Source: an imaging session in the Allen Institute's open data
# A visual neuron that bursts for only part of what its synapses report

Near the top of layer 2/3 in the primary visual cortex of one mouse sits a neuron with narrow tastes. Judged by its calcium, it fires at a few repeatable moments of a feature film, and at a few moments of a moving stripe pattern. When the same film is shuffled it falls almost silent. Drifting gratings, the standard test of a visual neuron, draw no detectable response from it in any direction.

On gratings alone, this cell would be filed as unresponsive. In this session, however, the glutamate arriving on its dendrites was visible too, and it shows that the cell hears about the stimuli it does not answer. Seven in ten of its sampled synapses distinguish the directions of a grating, and nearly two thirds follow the shuffled film, mostly faintly. The average rise in glutamate differs about twofold between these stimuli, while bursting is close to all or none.

## The cell and the experiment

A layer 2/3 pyramidal neuron collects thousands of excitatory synapses from its neighbours, from layer 4, from the thalamus and from other cortical areas. Each releases glutamate, usually onto a dendritic spine. The neuron weighs this excitation against inhibition, and fires when the balance crosses a threshold.

The cell studied here has spiny dendrites and is presumably pyramidal. Its body lay 113 µm deep in a 14-week-old wild-type male. It carried a green glutamate sensor, iGluSnFR4f, which is sensitive enough to detect single vesicles (Aggarwal and colleagues, Nature Methods, 2025). It also carried a red calcium sensor, RCaMP3, as a proxy for its own firing. A fast two-photon microscope followed both at up to about 200 samples per second, in two planes.

There were 50 distinct release sites, each probably one synapse or a very few. Thirty-five lay at the level of the cell body, within 70 µm of it. Fifteen lay on higher branches, 65 µm deep. Calcium in the branches of both planes rose with calcium in the cell body, as expected if they belong to one neuron. The upper plane was lost for about a quarter of the session, so figures for pooled glutamate refer to the deeper 35 sites.

For 65 minutes the mouse watched a screen, with no task, and was free to run on a wheel. It saw three clips from the film Touch of Evil, shuffled versions of those clips (presumably the same frames in random order, 30 a second), and five minutes of "zebra noise", a pattern of shifting stripes. Each was shown five times. Between them came full-screen gratings, drifting in eight directions at two cycles per second, 20 times each. Glutamate rose about 85 ms after a grating appeared, a normal delay for this cortex.

## The cell fires for film and falls silent when it is shuffled

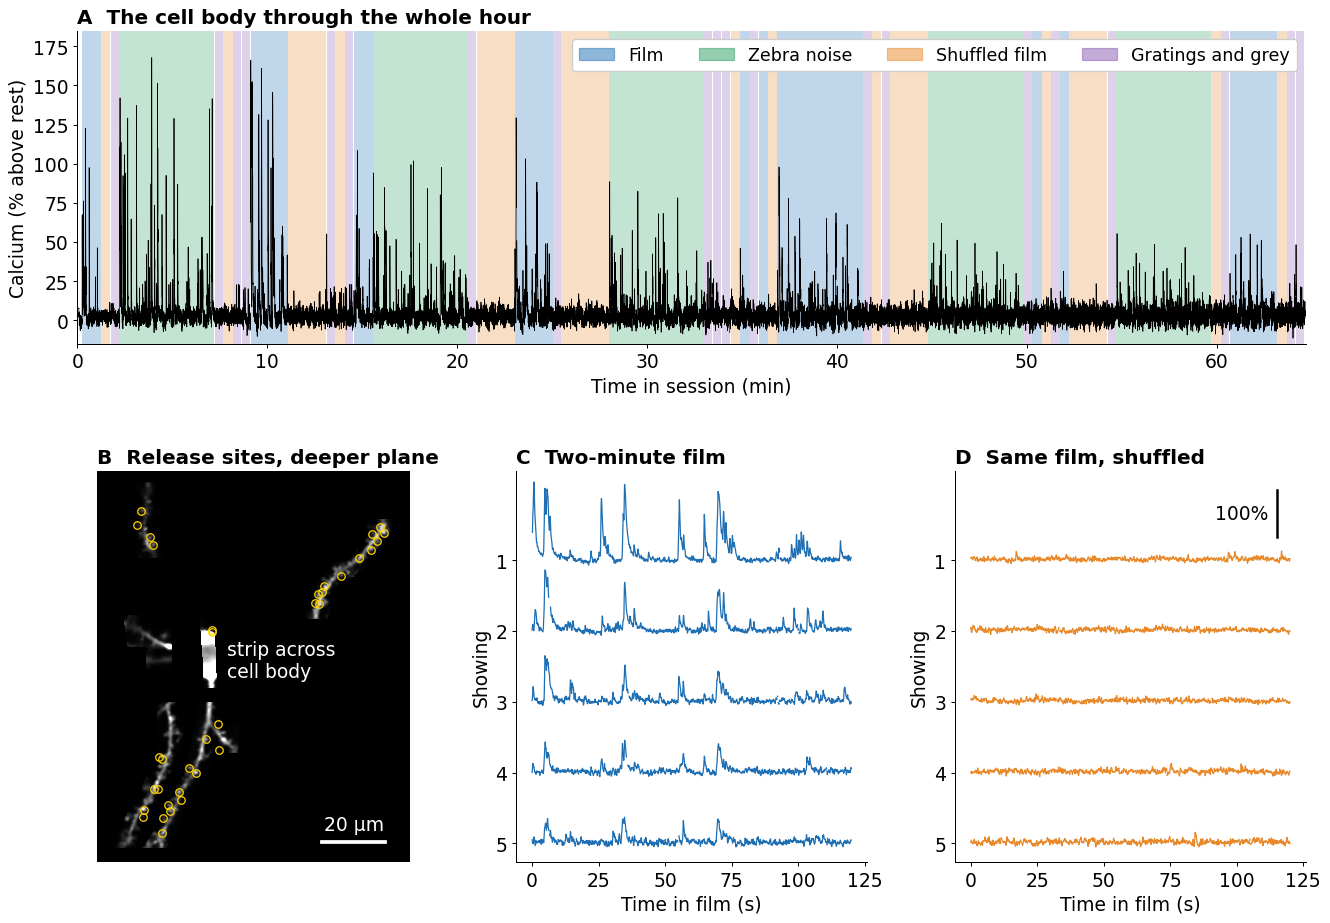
The cell body produced 70 large calcium events in 15 minutes of film, and 108 in 25 minutes of zebra noise. That is between four and five per minute for both. A large event here is a rise of at least 25% of resting brightness within 0.3 s, probably a burst of spikes. In 15 minutes of shuffled film the cell produced **one**. In 160 grating presentations it produced **none**. Even plain grey, mostly the one-second gaps between gratings, gave five events in just over four minutes.

The film responses were tied to content. Three moments of the longest clip, at about 5, 35 and 70 s, drove the cell on all five showings. Its calcium trace correlated at 0.61 between showings of film and 0.31 between showings of zebra noise. For shuffled film the correlation was indistinguishable from zero.

Inattention or fatigue is an unlikely cause of the silence. The stimuli were interleaved, and the mouse ran during half of the shuffled film and two fifths of the gratings. In the first half of the session, when the calcium signal was strongest, film gave 46 events and shuffled film none. Counting somewhat smaller events added only one to shuffled film and two to gratings. Isolated spikes could still have gone unseen, so the firm statement is that these stimuli failed to make the cell fire strongly.

Zebra noise contains no objects or scenes, so the cell does not need natural images. What film and zebra noise share is a spatially irregular pattern that changes smoothly. Shuffled film lacks the smooth change, and gratings lack the irregularity. The two failures may have different causes.

## Shuffling chops the input into brief pulses

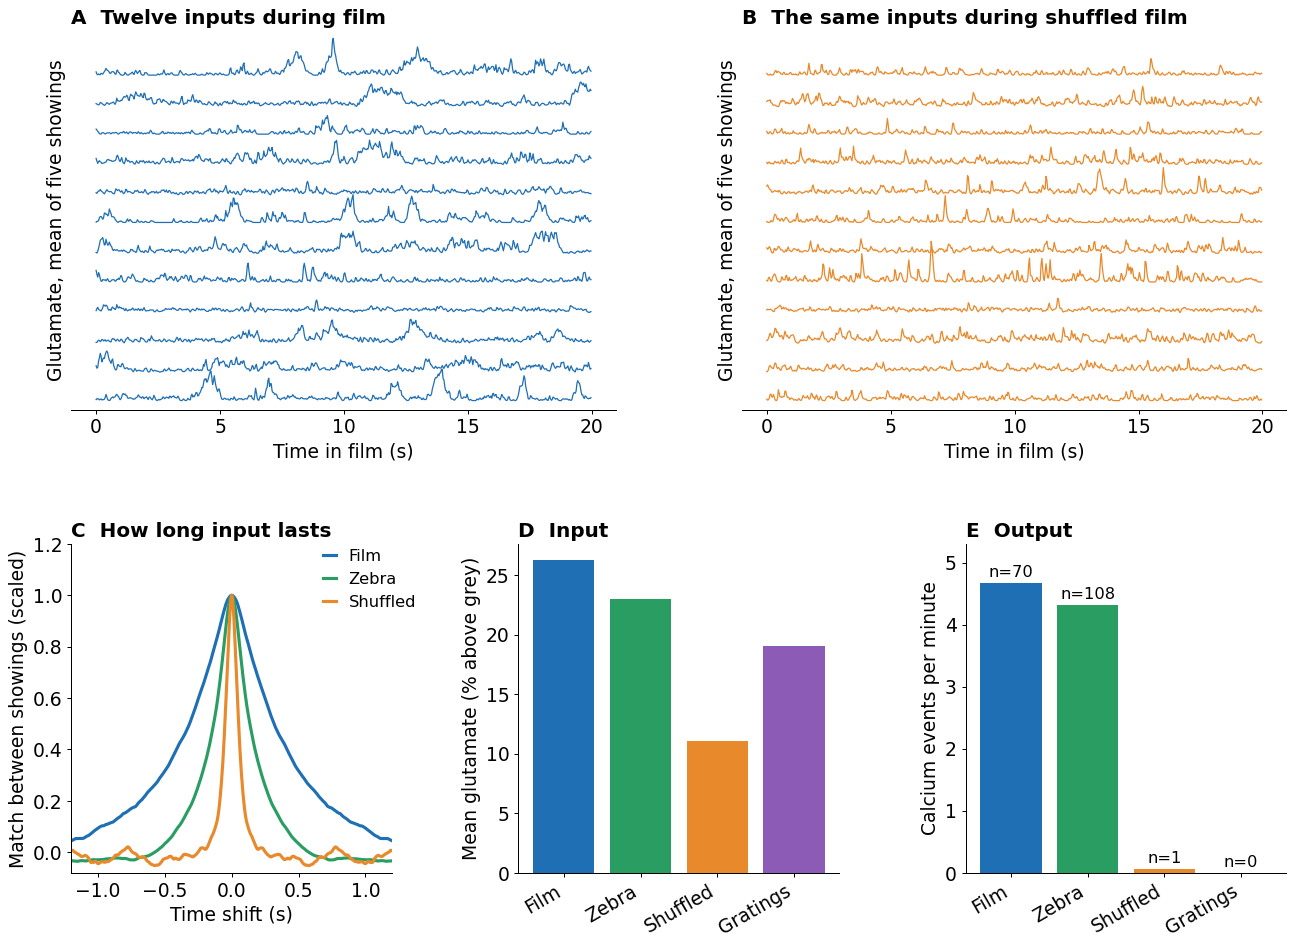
Most synapses had their own favourite moments. Of the 50 sites, 43 responded repeatably to film and 45 to zebra noise, more than chance alignment of the traces would give. A smaller majority, 32, responded repeatably to shuffled film. This was not a common flicker imposed by the screen, because 30 still did so once the signal shared among sites was set aside.

The form of the response changed greatly, as the twelve most reliable deeper sites illustrate. During film, a synapse released glutamate in long swells. During shuffled film it gave short pulses. Measured by how far two showings can be slid apart and still match (the full width at half height), the repeatable input lasted **0.63 s for film, 0.28 s for zebra noise and 0.11 s for shuffled film**. All 19 of the deeper sites with the clearest responses to shuffled film showed this shortening, as expected of inputs that track the picture.

The input also weakened. Pooled glutamate stood 26% above its grey-screen level during film and 11% above it during shuffled film. These percentages include a noise floor, so they serve best as comparisons. The repeatable fluctuations shrank to 29% of their variance during film. The loss fell on the slow components: those below 2 Hz dropped to a seventh, whereas the small share at 4–8 Hz grew almost fivefold. Single synapses became much less dependable. For the median site, the correlation between showings fell from 0.14 to 0.03.

Part of the selection therefore seems to happen before the signal reaches this neuron. In anaesthetised mice, visual cortex favours slower changes than the thalamus that feeds it (Camillo and colleagues, Frontiers in Neuroscience, 2020), and many of the presynaptic cells probably cannot keep up with 30 unrelated pictures a second. A plausible second step is that this neuron needs excitation to persist for a few tenths of a second before it bursts. That remains a guess, because shuffling reduced the strength and the duration of the input together.

## Gratings excite the synapses but not the cell

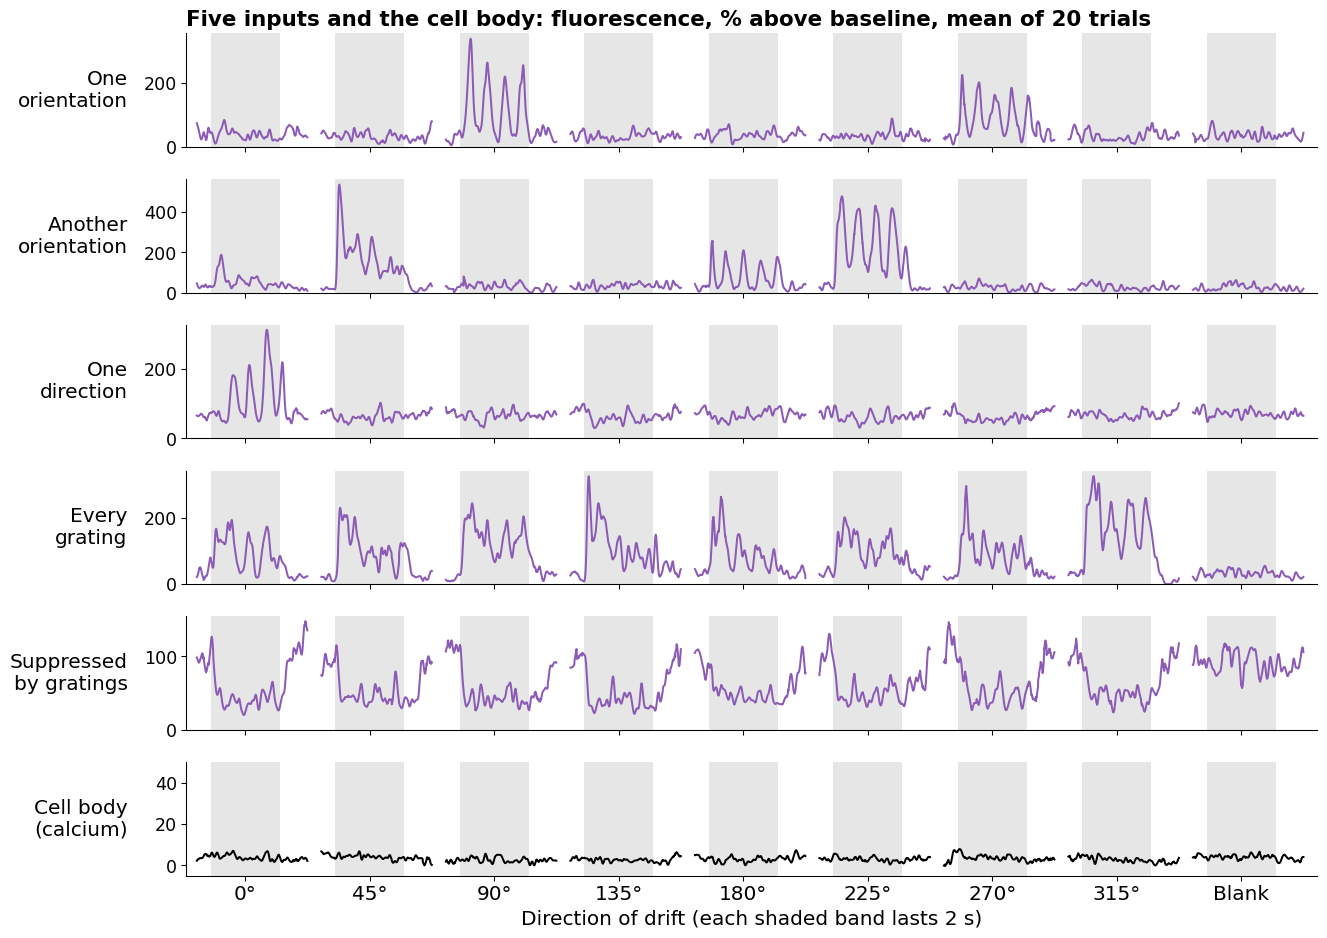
On average, gratings supplied nearly as much glutamate as a stimulus that worked. They raised the pooled signal by 19%, close to the 23% raised by zebra noise, and they lasted two seconds. Yet the cell body showed neither a response nor a preference. Gratings did give fewer strong surges. A half-second level that film and zebra noise exceeded 5% of the time was exceeded during only 1.7% of grating time, and 0.4% of shuffled film.

The synapses were often sharply selective. Thirty-five of the 50 responded differently to different directions, and 28 had a clear preferred orientation. At least 23 pulsed in time with the passing bars, as the axons of cortical simple cells or thalamic relay cells would. Their preferences covered all four orientations. Two neighbouring orientations took 19 of the 28, but that bias is within chance for so small a sample.

A few inputs worked in reverse. One released glutamate steadily on a grey screen, and its signal halved for every direction of grating, starting about 0.1 s after onset. It did so whether the mouse ran or sat still, and it also fell by 30–40% during the movies. One other site was convincingly, though more weakly, suppressed by gratings. Such "suppressed-by-contrast" cells are known in the retina, thalamus and cortex. Here their kind of signal arrives as excitation on a pyramidal dendrite, so a pattern on the screen withdraws some excitation while adding more elsewhere. The source of these axons is unknown.

One candidate for the cell's silence is inhibition, which the glutamate sensor cannot see. Most neurons in mouse primary visual cortex are suppressed by large stimuli (Ayaz and colleagues, Current Biology, 2013), and somatostatin interneurons supply part of that suppression (Adesnik and colleagues, Nature, 2012). But the movies were also large, at least 120° across, so it would have to be the uniformity of a grating that recruits the extra inhibition. There are two rival explanations. The one bar width and speed shown may not suit this cell's strongest synapses. Alternatively, inputs with such scattered preferences may seldom be active together in sufficient numbers, as the scarcity of surges hints.

## Fifty synapses give only a faint warning of a burst

Glutamate did rise before the cell fired. Pooled input was 10% above its usual level between 250 and 50 ms before the midpoint of a calcium rise, and 16% above it around the midpoint. The upper branches gave nearly the same figures, 10% and 18%. The early part of this increase precedes most of the calcium signal, so it is unlikely to be red light leaking into the green measurement.

But the warning was weak. The pooled level that accompanied a typical event was exceeded during 31% of film time, 22% of grating time and 14% of shuffled-film time, nearly always with no result. More than a quarter of the events came when pooled input was below its median. Given one moment with an event and one without, pooled glutamate picked the right one 64% of the time, against 50% for guessing. Weighting each of the 50 sites separately reached 71% on held-out stretches of the movies. Using only glutamate that preceded the calcium rise, the scores were 60% and 64%.

Twelve sites significantly shared the cell's preferred moments, but the likeness was slight. Even after averaging over showings, the best site correlated with the cell's output at only 0.28 (0.37 allowing for the slowness of calcium), and the median site at 0.02. No sampled synapse was a miniature of the neuron.

So loose a link cannot account for the silences. Allowing for running and for time in the session, the relation seen during film and zebra noise predicts about 55 events during shuffled film and 20 during gratings, not far below the 72 and 24 expected if glutamate is ignored. The cell produced one and none. That leaves room for inhibition and for amplification within dendrites, but it proves neither. Fifty sites are a tiny sample of thousands, and glutamate release says nothing about how strongly the receiving spine responds. A small group of strong, unseen synapses could be deciding when this cell fires.

## The inputs are only weakly coordinated

Inputs to a single cortical neuron are known to be diverse (Yates and Scholl, Frontiers in Synaptic Neuroscience, 2022). On this cell they were also nearly independent from moment to moment. Two deeper sites at least 3 µm apart shared their trial-to-trial fluctuations with a correlation of only 0.02 over tenths of a second, and 0.04 over whole seconds. Across the two planes, which share less optical noise, the faster figure was 0.008. The strongest common pattern accounted for 5.5% of the variability, against 3.5% by chance. No large group of synapses acted as a unit, although imaging noise and the randomness of release must hide some coordination among the presynaptic cells.

There was a little structure. Pairs that liked the same movie moments also tended to fluctuate together (rank correlation about 0.3), as expected if similarly tuned presynaptic cells share their own inputs. Sites 3–10 µm apart on a branch had slightly more similar movie responses than sites on different branches, 0.06 against 0.03. This is thin evidence of clustering. Pairs split between the two planes scored 0.05, and one of the best-matched pairs, at 0.46, lay 67 µm apart on separate dendrites.

Only five sites followed neither film nor zebra noise and had no grating preference. They should not be taken for a class of non-visual input. Four were unusually dim, and all lay at the rim of the cell body or near the edge of an imaged patch, where false detections are likely. Conversely, sites were found by their activity, so quiet synapses are missing from every fraction given here.

## Running raises the gain, and the inputs hold steady for an hour

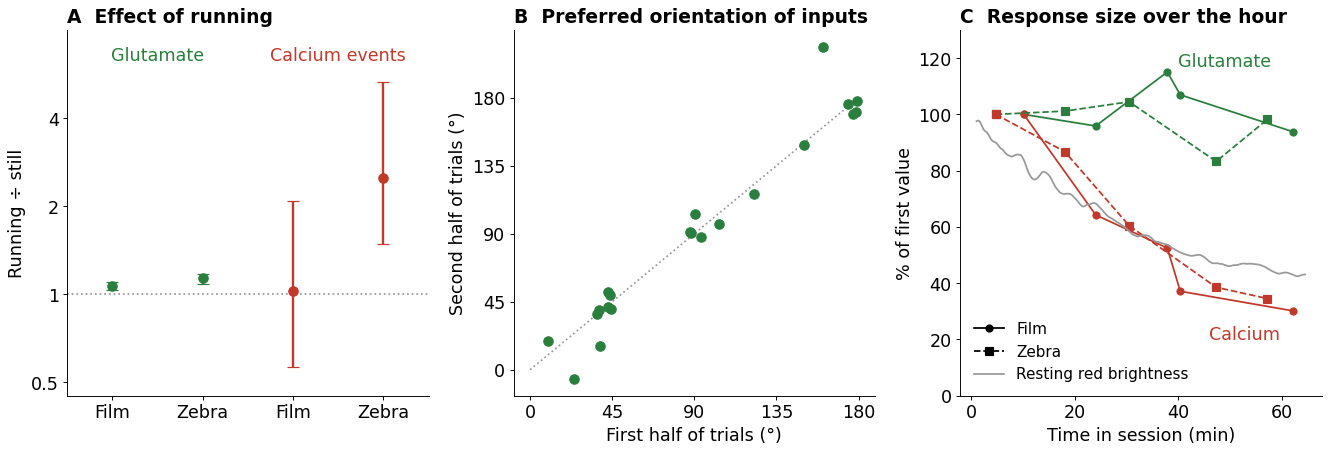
The mouse ran for 47% of the session, typically at about 39 cm/s. At the same moments of the same movie, running raised pooled glutamate by 7% during film and 13% during zebra noise. Twenty-seven sites increased significantly and four decreased. On a grey screen running brought no rise. The unresponsive sites also changed, in both directions, so brain movement may contribute to these small effects. Running halved the shared fluctuations among the deeper sites, from about 0.026 to 0.013, and lowered them in all five showings. This fits the familiar desynchronisation of an aroused cortex, although pairs split between the planes showed no consistent drop.

The effect on output could be much larger. During zebra noise the cell produced **2.5 times as many events** when the mouse ran (95% interval 1.5 to 5.3, the bars in the figure), and the excess appeared in every showing. During film the ratio was 1.0 (0.6 to 2.1). The difference between the two stimuli is only marginally significant. One reading is that the best film moments carry the cell well past threshold in any state, whereas zebra noise leaves it near threshold, where a little more excitation matters. Running is also known to weaken surround suppression (Ayaz and colleagues, 2013). If it did so here, it was not enough to release a response to gratings. Running cannot be separated from arousal or eye position in this session.

The synapses kept their preferences. Of 21 sites that were clearly orientation-tuned in the first half of the trials, 19 stayed within 22.5° in the second half, and the median shift was 6°. Their responses to the first and last showings of zebra noise, 52 minutes apart, matched as well as responses to consecutive showings did (0.19 against 0.17–0.20). For the long film the match slipped a little, to 0.14 against 0.15–0.21. The size of the glutamate response at the last showing was 94% of the first for film and 98% for zebra noise.

The calcium response, by contrast, fell to 30% of its first size for film and 35% for zebra noise, though the cell kept its three favourite film moments. It is tempting to see a neuron tiring of a familiar film while its inputs carry on. But the red sensor was fading too, to 43% of its first resting brightness. The responses are already scaled to resting brightness, so bleaching explains their fall only if about nine tenths of the remaining light was insensitive to calcium, far more than the surrounding tissue supplied. A degraded sensor, a cell harmed by the light and real adaptation cannot be told apart here. What the hour does establish is that these inputs did not habituate appreciably over five showings.

## What this cell shows

In this one neuron, in one mouse, lack of bursts did not mean lack of information. Its dendrites received a stable, varied and weakly coordinated set of visual signals, including sharply tuned reports of gratings that never made it burst. For shuffled film, the silence is foreshadowed in the input, which arrives weaker and about six times briefer. For gratings, the sampled excitation is nearly as large on average as for zebra noise but surges less often, and the cause may lie in inhibition, in how the inputs combine, or in synapses out of view. Showing such a cell small patches of grating while recording its voltage would help to tell these apart.

